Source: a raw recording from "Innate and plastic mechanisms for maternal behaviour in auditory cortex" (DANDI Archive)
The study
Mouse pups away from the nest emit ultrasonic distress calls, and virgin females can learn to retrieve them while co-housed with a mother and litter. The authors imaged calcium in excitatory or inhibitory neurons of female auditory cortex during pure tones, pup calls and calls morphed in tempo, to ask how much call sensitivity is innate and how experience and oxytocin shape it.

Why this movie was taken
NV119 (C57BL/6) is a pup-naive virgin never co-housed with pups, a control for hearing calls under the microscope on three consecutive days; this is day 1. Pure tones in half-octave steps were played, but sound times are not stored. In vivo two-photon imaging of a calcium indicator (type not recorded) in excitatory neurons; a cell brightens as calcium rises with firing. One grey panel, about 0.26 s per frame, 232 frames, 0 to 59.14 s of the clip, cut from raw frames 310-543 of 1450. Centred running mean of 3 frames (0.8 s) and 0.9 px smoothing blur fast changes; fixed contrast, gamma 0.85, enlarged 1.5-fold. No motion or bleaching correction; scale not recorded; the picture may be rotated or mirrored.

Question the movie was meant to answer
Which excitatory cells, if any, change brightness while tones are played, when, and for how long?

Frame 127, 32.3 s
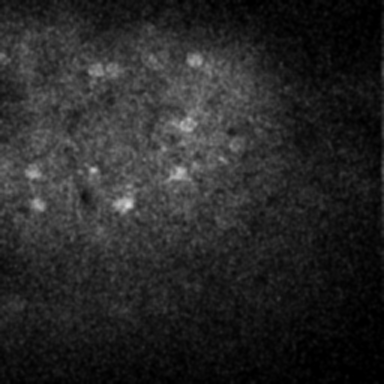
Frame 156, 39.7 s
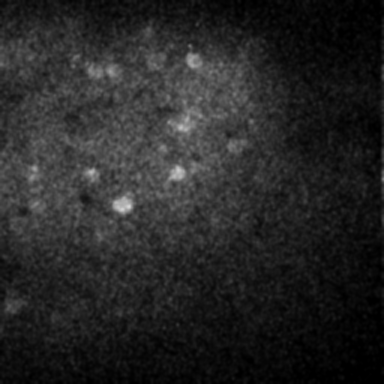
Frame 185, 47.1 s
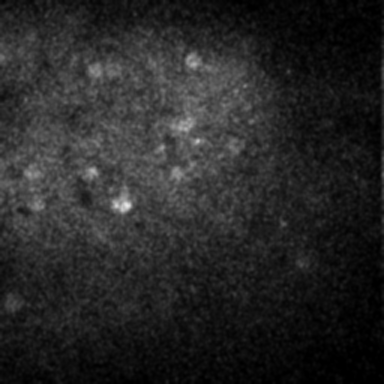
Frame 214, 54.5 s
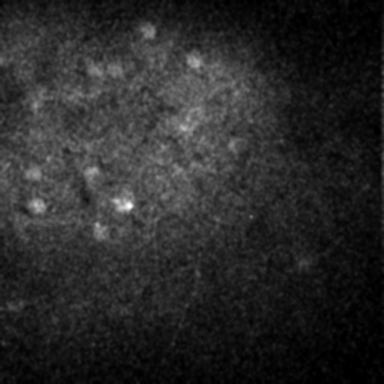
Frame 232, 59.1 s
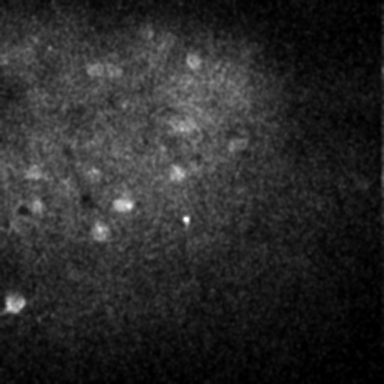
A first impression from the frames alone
A lit path appears to run between two co-active neurons, and the lower neuron seems to lead. Seen: at 54.5 s the long horizontal process and lower soma are already visible while the triangular soma is indistinct. By 55.6 s the triangular soma is bright, and its process toward the lower cell seems to meet that cell's upright process. This weakens my note that averaging hides the order, although three-frame averaging still limits it. Inference: possibilities are an excitatory contact, shared input with different thresholds, or processes crossing at different depths. The lower cell lit the same processes near 7.4 s without a comparable triangular-cell event, so any coupling would be weak or conditional.

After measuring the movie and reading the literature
One neuron lights half a second before another
In a listening mouse's auditory cortex one neuron and its branches lit about half a second before a second neuron nearby, but this clear order was seen in one event only, could easily be chance, and the apparent bridge between the cells lit last, so it does not show one cell driving the other.

The tests that would show a connection could not be run: there are no sound times, no depth stack, no stimulation and no raw full-length recording. What remains is one clear event in one pair of cells, out of two lower-cell events free of large motion.

A firing cortical neuron fills with calcium, and its dendrites often brighten with the cell body (abstract). At about 54 s, two neurons in the auditory cortex of a pup-naive virgin did this in turn. The lower soma and its horizontal process were about 5 SD above baseline at frame 214, when the triangular soma was still at baseline; the triangular soma rose at frames 215-216. The fitted lead is 0.51 s (95% 0.26-0.90 s), and the lower cell led in 48 of 48 analysis variants. Tissue shifts were small, and neither soma was clipped by the display at onset. Averaging over three frames blurs both cells alike; it limits precision, not order. The triangular cell's peak is clipped, so nothing is claimed about it.

The lit path fails as evidence for transmission. Its middle segment was at baseline at frames 214-215 and rose to about 4 SD at frames 217-219, after the triangular soma. It is faint, so an earlier weak signal could be missed. The simplest reading is branches of two cells overlapping in a flat projection of one optical section. Whether they touch is untested.

Does the pairing mean anything? Random shifts bring the two cells' onsets within three frames 31% of the time, and within one frame 13%. The triangular cell rose twice without the lower one. Across the field, co-onsets were not clearly more common than chance (7 against 5.3, p = 0.25). On the other side, at the other clean lower-cell event, near 7 s, the already bright and partly clipped triangular cell may also have risen. The first reader's statement that it did not is unproved, and some shared activity is possible. Also against a tidy order, a process right of the triangular soma was slightly bright (2.2 SD) before that soma rose.

I favour chance overlap (about 52%), then shared input (35%); drive between the cells is about 8%. Half a second is much longer than one synapse needs (established knowledge). In another recording of the same field the lower soma was not visible, so the pair could not be tested.

The source paper was not available. The nearest paper opened shows that stimulating one auditory cortex neuron raises activity in close neighbours. Beyond that, this movie adds one untested sequence.

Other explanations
1. Shared input, such as a tone or local active state, with different latency: about 35%. For: possible joint rise at f27-28, zero-lag correlation. Against: none of the other 14 somata scored had an onset within 3 frames of f215 at a 4-SD threshold. The deciding test, alignment to sound times, cannot be run.

2. Excitatory drive from lower to triangular cell, direct or through others: about 8%. For: lower leads in 48 of 48 analysis variants of the one event. Against: 1 clear event; 0.26-0.90 s is far longer than one synapse needs (established knowledge); middle segment lit last; triangular cell rises alone. Stimulation or paired recording cannot be run.

3. Order created by display, motion, focus, averaging or scan timing: about 5%. For: 0.256 s frames, 3-frame mean, 8-bit display and clipping; a weak early triangular rise could be hidden, and the process to its right hints at one. Against: no clipping at onset, unregistered data agree, scan-row offset at most about 0.04 s (inference).

Contact or crossing at different depths cannot be decided in one plane.

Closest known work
Nearest opened: PMC11905346 (passages read). Same: excitatory neurons of mouse auditory cortex, where stimulating one raises activity in close neighbours. Differs: causal, many targets; says the method generally cannot reveal synaptic pathways. Left as new: only one untested sequence in one pair, so nothing established.

PMC6968873 (passages read). Same: correlated, spatially compact groups in mouse auditory cortex. Differs: spontaneous activity, no pair onset order.

PMC3871709 (passages read). Same question of inferring couplings from calcium signals; differs: simulation, where millisecond-range precision mattered most.

PMC9925052 (abstract only): modelled repeatable sequences from single spikes; differs: turtle-based model.

PMC6974354 (abstract only): dendrite and soma calcium highly coupled within layer 5 cells; differs: visual cortex, no pair.

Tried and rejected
- Loading script failed on a missing module, redone.
- First onset fit returned NaN from degenerate templates, discarded and redone.
- Population co-activity excess (20 against 12.2) withdrawn: not present once motion-adjacent frames are removed (7 against 5.3, p = 0.25).
- Triangular plateau and order of the lower cell's second step withdrawn: clipped pixels.
- f62-64 rise rejected for tissue motion.
- Thin-process onsets not ordered against their own soma: bootstrap spans up to several frames.
- Undoing the 3-frame mean by differencing was too noisy for the lower soma (steps at most 3.5 MAD-SD in the late event).
- Not runnable here: raw full recording, sound times, z-stack, paired recording, photostimulation.

